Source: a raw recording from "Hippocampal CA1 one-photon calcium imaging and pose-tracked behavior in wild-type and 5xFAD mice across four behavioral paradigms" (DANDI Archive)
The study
The collection is meant for asking how CA1 cells represent place, movement, objects and context across days, genotypes and treatments (saline or MK-801), in open fields and a contextual fear task. This clip is one of many and was not chosen for what it shows; it may be uneventful.

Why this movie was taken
It records a wild-type male mouse (F38, 11 months), freely moving on its first 5-min exposure to a fear-conditioning chamber, a week before any shock or injection in this task. Dorsal CA1 expresses GCaMP6s (brighter when calcium rises), imaged by head-mounted miniscope through a GRIN lens. Left: fluorescence, fixed contrast. Right: local dF/F above each pixel's 30th percentile in the clip, diffuse background removed, black 0 to white +16.6%; field-wide changes show only on the left. 178 frames, each averaging 10 raw frames, about 0.34 s apart; 0-59.43 s, starting 41 s into the session. Pixels 2.5 µm. Rigid motion correction; no bleaching correction stated. The behaviour video is not shown; its motion index is highest at 18-20 s and low around 36-46 s, with no freezing bouts of 1 s or more.

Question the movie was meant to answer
Which places in the CA1 field change in calcium signal while the mouse explores a new chamber, when, and is there any relation to body movement?

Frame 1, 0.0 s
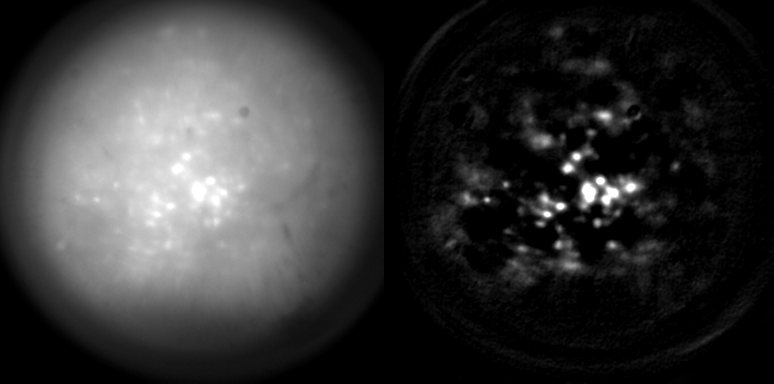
Dorsal CA1 is a thin sheet of mostly pyramidal cells, driven by CA3 and entorhinal inputs and held sparse by local interneurons. In other work, a subset of these cells fires in particular places, often in bursts, and in a new enclosure place fields can appear within minutes. Each burst opens voltage-gated calcium channels. GCaMP6s binds the calcium that enters and brightens, then fades over a second or more, so a spot reports recent firing rather than single spikes. The recording asks which cells are recruited as this wild-type mouse explores an unfamiliar chamber, and whether recruitment follows movement; no shock has been given here.

Already, 41 s into the session, a minority of the network has calcium above its own low level for the clip. A tight group of roughly soma-sized spots near the centre of the field is strongest, with a neighbouring pair and a looser group also active, while much of the surrounding tissue stays near its reference. The broader, blurred patches are probably cells below focus or neuropil. The even glow in the raw fluorescence mixes resting indicator with out-of-focus light. One frame cannot show whether the central cells have just fired together, are decaying from earlier bursts, or include overlapping neighbours, nor link them to place or movement.

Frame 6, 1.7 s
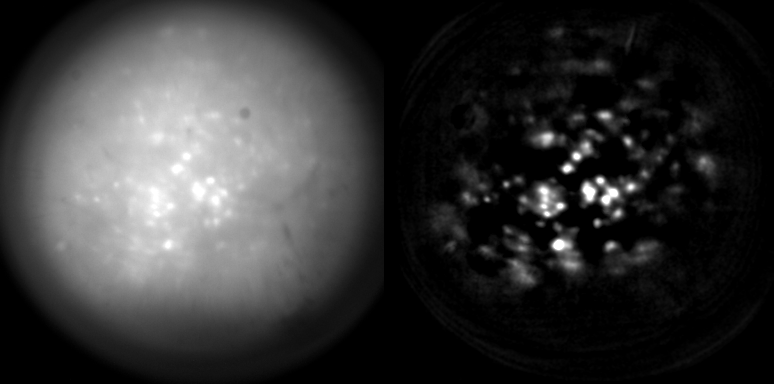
Activity is passing from one small set of CA1 cells to a partly different one, rather than rising across the whole sheet, and the newcomers start close together. Around 0.7-1.3 s roughly a tenth of the resolvable sources step up within about a second, more than chance alignment would usually give. One cell below the looser group climbs from about 0.7 s and is among the strongest by 1.3-1.7 s. A climb lasting about a second suggests a train or several bursts, with calcium entering faster than it is cleared. The top of the looser group also jumps at 1.3-1.7 s, and the haze around its distinct spots is probably active neuropil or cells out of focus.

The central cells are still bright, but the largest patch shrinks slightly and the outermost cell fades by almost half. That favours decay from firing before or near the clip's start, the option left open earlier, although the brightest cells exceed the display range, so some may still be spiking. Several dimmer cells on the far side of the central group emerge around 1.3 s; a slight focus shift could contribute. Neighbours rising together may share input or overlap optically, and nothing here yet ties them to movement.

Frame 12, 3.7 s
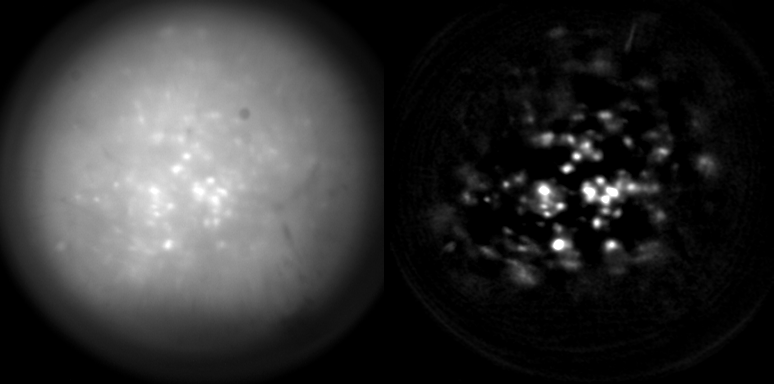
CA1 keeps recruiting individual cells within a pattern that otherwise persists, so the active set is turning over piecemeal. One cell just below the central group climbs from about 2.0 s, peaks near 2.4-2.7 s, then eases. Another, further below, builds more slowly, tops out near 3.0-3.4 s and stays bright through 3.7 s. The top cell of the looser group reaches the top of the display range by about 2.0 s and stays there while the haze around it thins, so its patch shrinks without showing that the cell itself has slowed. These different time courses suggest separate spike trains rather than one shared volley or a focus shift, which should move neighbours together.

Broad patches along the lower side of the field fade while compact cells there hold or gain, consistent with waning neuropil or out-of-focus activity. The strong cell below the looser group remains bright, from continued firing, slow GCaMP6s decay, or both. At 3.7 s, signal extends outward beside the central group; whether it is several somata or a process is unclear.

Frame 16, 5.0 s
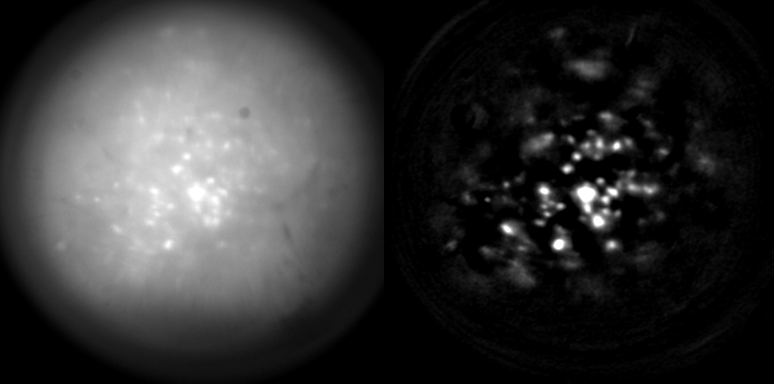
One CA1 cell, or a tightly overlapping pair, on the looser-group side of the central cluster fires strongly: its GCaMP6s signal jumps between 4.0 and 4.4 s, also in the raw fluorescence, and stays high. The abrupt onset suggests a strong burst, and the plateau continued spiking or slow indicator decay. The patch's spread probably reflects display saturation and scattered light, though a dimmer spot beneath it also rises, perhaps a neighbour.

Other cells follow on their own schedules. The cell just below the cluster, which had eased after its earlier peak, climbs again by 4.7-5.0 s, so it has probably fired a second train. One below the looser group and another beside the upper group also emerge. Meanwhile the haze around the looser group fades, and the cluster's opposite bright cell weakens.

The outward extension resolves into at least two spots, favouring separate somata over one process. Some broad patches change around 4.4 s, so a slight focus shift may contribute.

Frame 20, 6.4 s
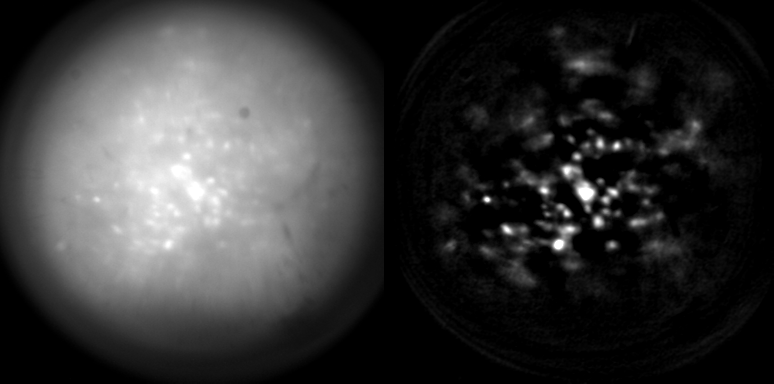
CA1 shifts from piecemeal turnover to a broader, nearly simultaneous recruitment, the most synchronous step so far. Until 5.7 s the active set mostly persists or eases, with the cell just below the central cluster and the top cell of the looser group declining, as expected when firing slows and GCaMP6s releases calcium. Around 6.0 s a source rises between the neighbouring pair and the strongest central cell. By 6.4 s others have joined it: cells within and around the looser group, one just above the strong lower cell, a small outlying cell beyond that group, and a patch on the opposite side of the cluster.

The raw fluorescence jumps too, but by the same 6-7% from the centre of the field to its rim, so scattered neuropil light, blood volume or illumination could all contribute; only the compact cells are local evidence of firing. A shared increase in CA3 or entorhinal drive, or brief release from inhibition, could recruit them, but the trigger is unseen. Movement is not rising: the index is moderate at 4-6 s (246) and falls to 75, among the lowest of the clip, for 6-8 s. Slight image displacement precedes the widest rise, making lateral motion a poor explanation; a focus change remains possible.

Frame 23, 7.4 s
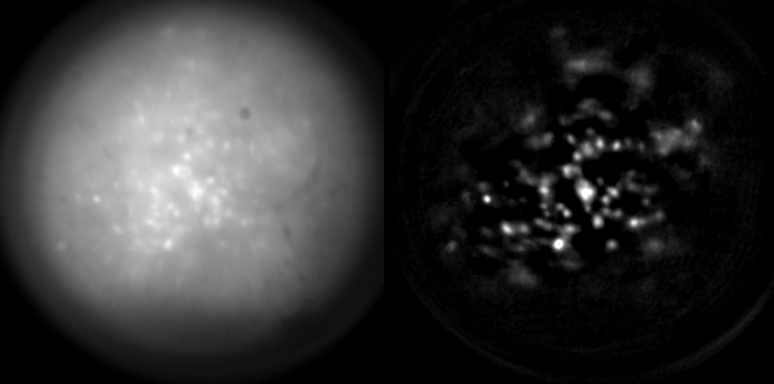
The field-wide part of the joint rise collapses within about a second, while most of the newly recruited CA1 cells fade only slowly. Raw fluorescence falls by 6-8% from the centre to the rim of the field alike, so this loss mainly concerns scattered neuropil light, blood volume or illumination and says little about individual cells. The strongest central cell, still near the top of the display range, and its bright neighbour lose a little, and the cell just below the cluster dims clearly from its 5.0 s peak, as expected when firing slows and GCaMP6s releases calcium. Haze along the lower side also thins. The small outlying cell holds its new level and the strong lower cell declines only slightly, from continued spiking, slow calcium clearance, or both.

Against this decline, a blurred source beside the neighbouring pair grows from about 7.1 s, while the source that rose near it at 6.0 s weakens. The broad patch beyond the pair also strengthens, probably out-of-focus cells or neuropil. These opposing changes argue that a brief shared input has ended without silencing the recruited cells, though a small tilt in focus could mimic some of them. The mouse is moving little at this point.

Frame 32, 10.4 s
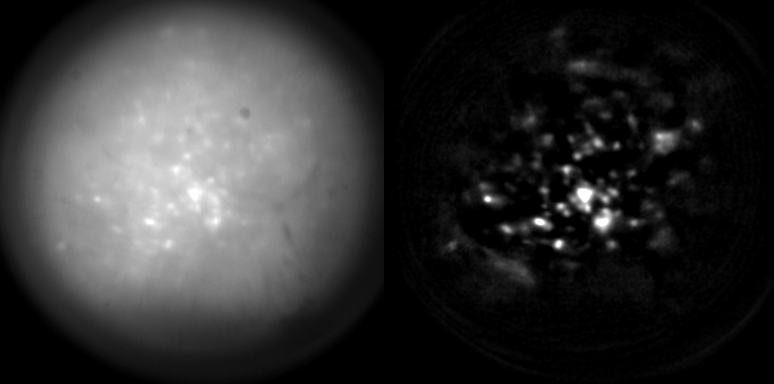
CA1 concentrates its strongest activity in two neighbouring spots as much of the surrounding set quiets. The strongest central cell, which was dimming, brightens again from about 8.1 s, peaks near 9.4 s and then eases, so it has probably fired another train. The source just below the cluster jumps around 8.4 s and climbs to 9.4 s. Its centre moves outward while nearby cells stay put, so an adjacent cell has probably joined or replaced the one that fired earlier. Both rises also appear in the raw fluorescence. Their near-coincidence could reflect shared input, but one pairing cannot show it.

A cell above the strong lower cell also gains and holds, while the strong lower cell declines, as do the row of spots in the upper group and much of the looser group's haze. Beyond the upper group, a broad patch strengthens from about 8.7 s, probably defocused cells. Faint elongated signals near 10.1-10.4 s may be processes or a focus shift.

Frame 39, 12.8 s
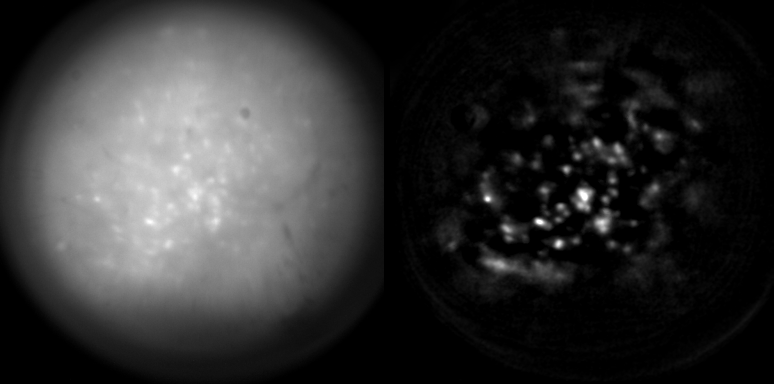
CA1 activity spreads away from the two dominant sources and becomes more evenly shared among weaker cells. The central source and the one below the cluster hold until about 11.1-11.4 s, then dim in both views, so their trains have probably slowed or ended while calcium is cleared and GCaMP6s fades. As the lower source dims it breaks into several lobes, supporting the earlier idea that neighbouring cells overlap there. The strong lower cell keeps declining.

Meanwhile a chain of small cells on the outer side of the cluster strengthens from about 11.1 s and persists. A further spot appears by 12.1-12.4 s beside the small pair on the cluster's opposite flank, and the upper group gains a second active patch by 12.4-12.8 s. Haze along the lower side brightens and lengthens, probably neuropil or defocused cells.

Edge-like signals around a fixed dark spot at 12.1-12.4 s indicate slight displacement, so the late, diffuse gains are less secure than the earlier cell-sized changes.

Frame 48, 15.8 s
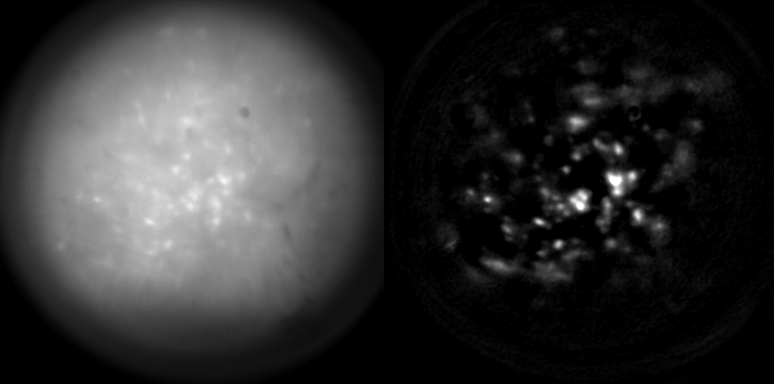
CA1 recruits a new set of cells on the outer side of the central cluster, while the source below the cluster goes quiet. First, one cell in the upper group brightens by 13.4 s, holds to about 14.1 s and then eases, consistent with a brief train. By 14.8 s a cell just beyond the outer chain lights up. A neighbour between it and the chain follows by 15.4 s and becomes the strongest source at 15.8 s, when another appears further down that side. These gains also show in the raw fluorescence, and their stepwise onset suggests separate bursts, perhaps under shared local drive.

The central source, after dimming, gains a strong lower lobe from 14.8 s, probably an adjacent cell firing. The source below fades and narrows as its calcium clears. Blurred patches above the upper group and on the outer side also strengthen, but edges around the dark spot from 14.8 s indicate displacement, leaving those less certain. All this precedes the 18-20 s movement peak.

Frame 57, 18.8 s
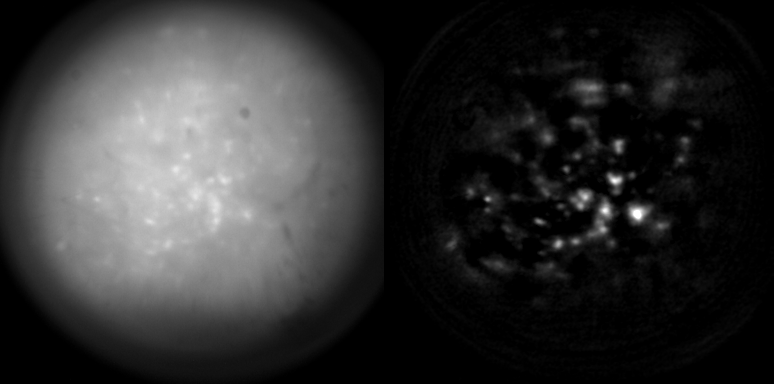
CA1 hands its strongest activity down the outer side of the central cluster, then a local group fires as the movement peak starts. The cell that dominated at 15.8 s holds briefly, then fades through 18.8 s, and the central source with its lower lobe also dims, as expected when firing slows and calcium is cleared. The cell further down the outer side strengthens by 16.1 s and stays bright, probably through repeated bursts or slow clearance.

Between 18.1 and 18.8 s the clearest recruits are cells on either side of the quiet source below the cluster, which itself stays near baseline; with fainter neighbours they form a curved string of spots reaching toward the lower side. The brightest of them rises about fourfold within a second, while the outer cell gains only modestly. Several neighbouring cells have probably fired together, though a process or neuropil could fill the gaps between spots.

The timing fits drive linked to running, but few sources join and one coincidence cannot establish it. Raw fluorescence also rises by 5-7% from centre to rim, so haze and blurred patches that change at the same moment are less secure than the string's compact spots.

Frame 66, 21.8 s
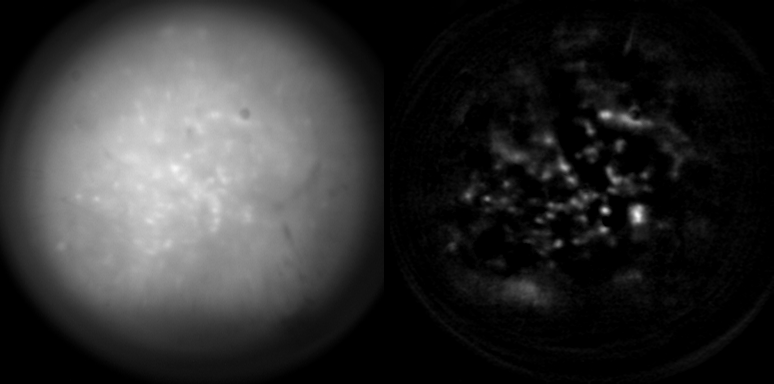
The local string of CA1 cells peaks during the strongest movement and fades, and then a wider, weaker set steps up almost together. The spot at the string's top and the one at its bend brighten to about 19.1-19.8 s, then dim through 21.8 s as their firing probably slows and GCaMP6s releases calcium. The string breaks into separate spots as it fades, favouring several cells over one process. From 20.1 s, small sources across the cluster's inner flank become more distinct, suggesting that more cells are contributing modest bursts.

The outer cell dims until 20.8 s, then strengthens and gains a second lobe by 21.8 s, from renewed firing or an overlapping neighbour. At 21.5-21.8 s an elongated source beside the fixed dark spot emerges with many small sources, slightly more than chance alignment would give, probably from cells plus neuropil. The motion index has fallen from its 18-20 s maximum (950) but is still high (531), so this wider recruitment is compatible with continuing movement without following its peak. Edges around the dark spot and shifting broad haze indicate displacement or defocus, making the late elongated and diffuse signals less secure.

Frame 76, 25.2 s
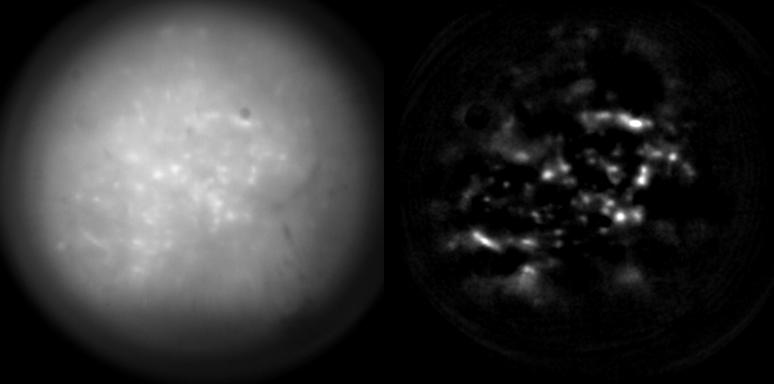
CA1 sustains a local active patch for several seconds, then recruits cells at several separate sites together. The elongated source beside the dark spot strengthens through 23.5 s and persists in both views, so displacement alone, a concern earlier, is now a poor explanation. Its strongest part shifts from one end toward the other, favouring overlapping cells over a single process, though neuropil may contribute. Meanwhile the two-lobed outer cell fades to about 23.8 s as firing probably slows and calcium is cleared.

A source between these two appears at about 23.8 s and grows. Between 24.5 and 25.2 s a neighbour on the outer cell's cluster side, several spots farther outward and a streak on the opposite flank join it, more sources at once than chance alignment would give. Shared CA3 or entorhinal drive could explain this near-coincidence. It comes after the 18-20 s movement peak and the high index of 20-24 s, when movement is moderate. Raw fluorescence also rises by 5-8% from centre to rim, and abrupt haze changes and a newly outlined dark disk at 25.2 s indicate displacement or refocusing, which may exaggerate the joint rise but cannot readily produce such separate compact sources.

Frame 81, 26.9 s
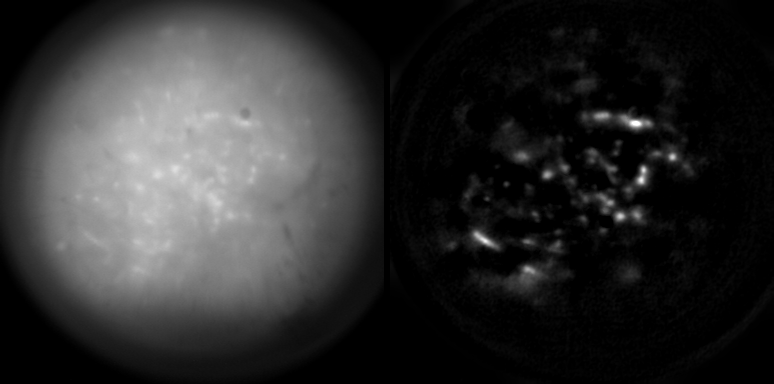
CA1 adds no clear new cells here; the jointly recruited set holds briefly and then fades together, suggesting that the shared drive has ended or weakened. The outer cell's cluster-side neighbour is strongest around 25.2-25.5 s and dims steadily to 26.9 s, as does its partner. The spots farther outward and the central source weaken more modestly. A decline over more than a second fits GCaMP6s releasing calcium after firing slows, although sparse continuing spikes could prolong it.

The elongated source beside the dark spot and the streak on the opposite flank lose less, so their cells or neuropil may still be active. The streak narrows but outlasts the dark disk that appeared with it, which makes refocusing alone a weaker explanation for its signal. Raw fluorescence also falls across the field, consistent with waning neuropil and defocused activity, but a focus or illumination change could contribute; a crescent at the dark spot from 26.5 s shows renewed displacement.

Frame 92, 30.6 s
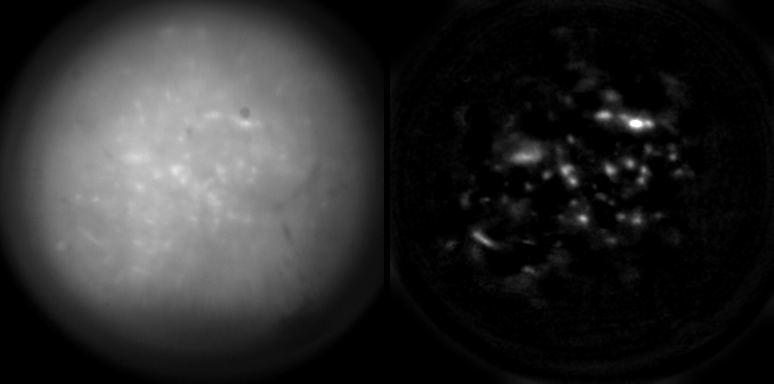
CA1 returns to staggered local recruitment after the joint rise faded. Between 26.9 and 27.5 s a two-lobed source near the centre of the field jumps in both views, probably two adjoining cells bursting together. It then dims slowly but is still visible at 30.6 s; a fall of about a third in three seconds is typical of sources in this animal, so slow calcium clearance is enough to explain it and continued spiking need not be assumed.

A second step comes by 29.5-29.9 s, when two cells light up between that source and the outer cell pair, with another toward the lower side strongest at 30.6 s. The pair itself, the opposite-flank streak and the lower-side patch weaken, so the active set is being replaced rather than enlarged.

Beside the dark spot, one end of the elongated source intensifies while the other eases, strengthening the case for separate cells. A blurred patch on the opposite side of the central source grows from about 28.2 s, even as the field-wide fluorescence falls, probably defocused cells or neuropil. None of this coincides with the 18-20 s movement peak.

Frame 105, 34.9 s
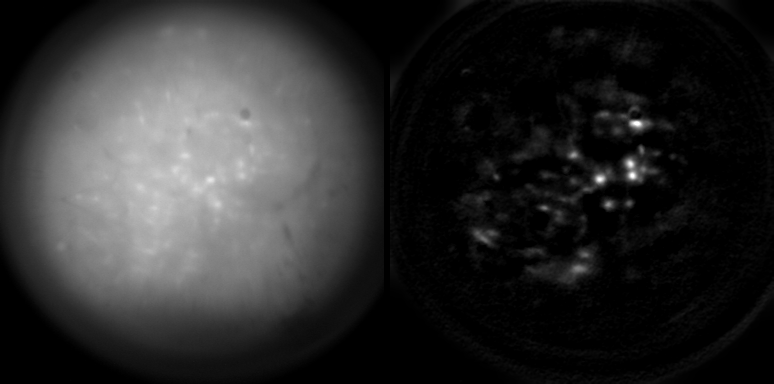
CA1 lets its old set fade through a second bout of movement, then replaces it with a cluster on the outer side of the field's centre. The motion index rises to 569 at 30-32 s, yet almost no source begins a new transient then. The two-lobed central source dims to a faint trace by 34.2 s, as expected when firing stops and GCaMP6s releases calcium. The blurred patch beside it, whose growth I noted earlier, thins from about 31 s. The source beside the dark spot loses its weaker end while its strong end persists longer, again favouring separate cells.

From 33.6 s, cells around the outer pair strengthen, and by 34.2-34.9 s two compact neighbours dominate. Another cell between them and the centre jumps by 34.9 s, with two more below; the strongest gains also show in the raw fluorescence. Staggered onsets suggest separate bursts, perhaps under shared local input. A lower-side patch builds from 32.9 s, probably neuropil or defocused cells.

An outline at the dark spot at 34.9 s reveals displacement, so the last additions are less secure than the pair, which began brightening earlier. Vigorous movement is thus not enough to recruit this part of CA1, and the new recruitment follows the bout rather than accompanying it.

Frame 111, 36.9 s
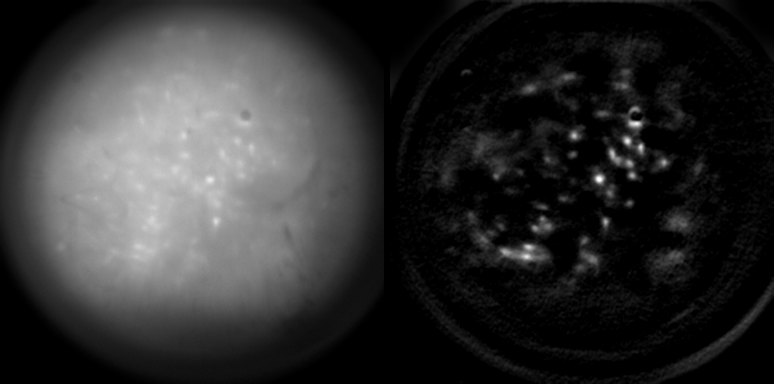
CA1 shifts from a few dominant cells to a broader, more scattered recruitment as the mouse enters its low-movement period. The cell between the outer pair and the centre strengthens to about 35.6 s and stays bright, so the late addition I called insecure was probably real firing. A cell on the cluster's inner flank joins by 35.3 s, peaks near 35.9-36.3 s and eases, while the compact pair and the two cells below it dim as calcium is cleared.

From 36.3 s, and mostly by 36.6-36.9 s, several cells between the pair and the dark spot light up, along with a spot below the centre, others in the looser set and an elongated lower-side source. More sources start together than chance alignment would give, just as the motion index drops to the clip's lowest value (62 at 36-38 s). Shared input could explain this. Ripple bursts occur at rest in other work, but CA1 ensembles in novel exploration also synchronise outside contralateral ripples, locked to theta [PMC12517686], and neither rhythm is measured here. Outlines at the field edge and dark spot from 36.3 s reveal a shift of about 5 µm, so the diffuse patches are less secure than the compact cells.

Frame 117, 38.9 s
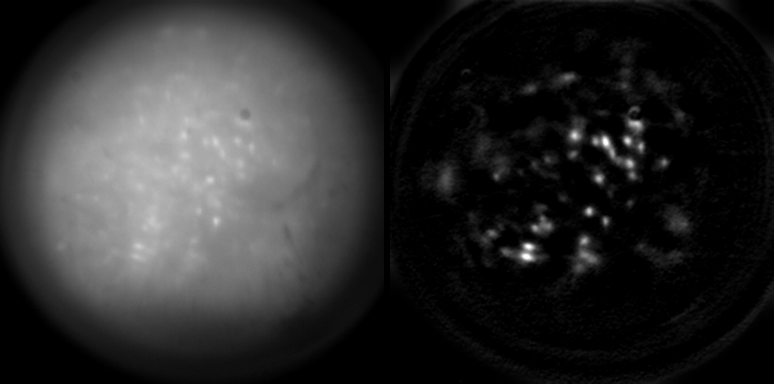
CA1 does not fall silent as movement stays low: the broad recruitment outlasts a single brief burst, and local handovers continue inside it. The elongated lower-side source, which I treated as partly insecure, resolves into two compact spots that are strong by 37.3 s in both views, so it is probably two adjoining cells with neuropil around them. They ease only by 38.9 s.

Below the centre, one cell peaks near 37.3 s and then fades, while a neighbour appears by 37.6 s, peaks around 38.3 s and dims slightly, consistent with separate bursts. Near the dark spot, a small source emerges at 37.3-37.6 s and the curved string beside it brightens by 38.3 s, probably overlapping cells, though a process is possible. The cell between the outer pair and the centre gradually fades.

These opposing changes occur while the dark spot's outline alters little, making displacement an unlikely sole cause. Haze over the looser set thins, suggesting waning neuropil or defocused activity.

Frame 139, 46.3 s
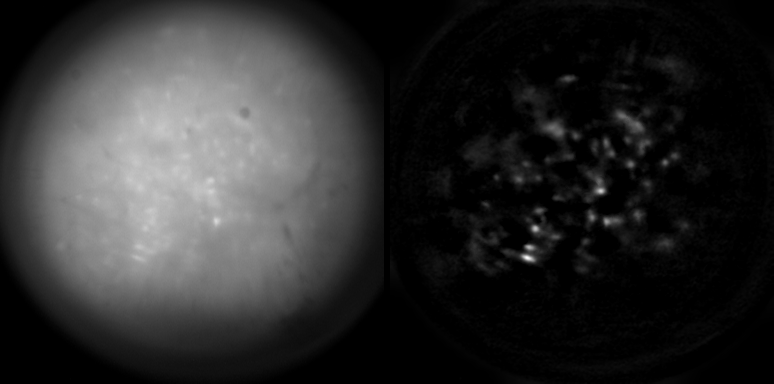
CA1 activity runs down slowly through the low-movement period, with only brief local handovers, and a new, partly diffuse rise starts as that period ends. The cells and curved string near the dark spot fade steadily from 40.3 to 45.0 s, as expected when firing thins and calcium is cleared. Against this decline, a cell above the looser lower set is strong at 40.3 s and then wanes. A neighbour toward the centre follows at 41.3 s, as does the small outlying cell beyond the string, and a source below the centre appears by 42.6 s and lasts to about 45.0 s. These staggered, short rises suggest separate bursts. The lower cell of the adjoining lower-side pair brightens again near 41 s and both stay bright for most of the interval, so repeated firing is likely there.

By 46.3 s a spot at the centre and others below it emerge and a blurred inner-flank patch that began by 45.0 s grows. Raw fluorescence also rises, but by about 4-6% from the centre to the rim, so it cannot show that central cells in particular are active. Renewed input is plausible for the compact spots, but the dark spot's outline fades at about the same time, so displacement or refocusing may contribute.

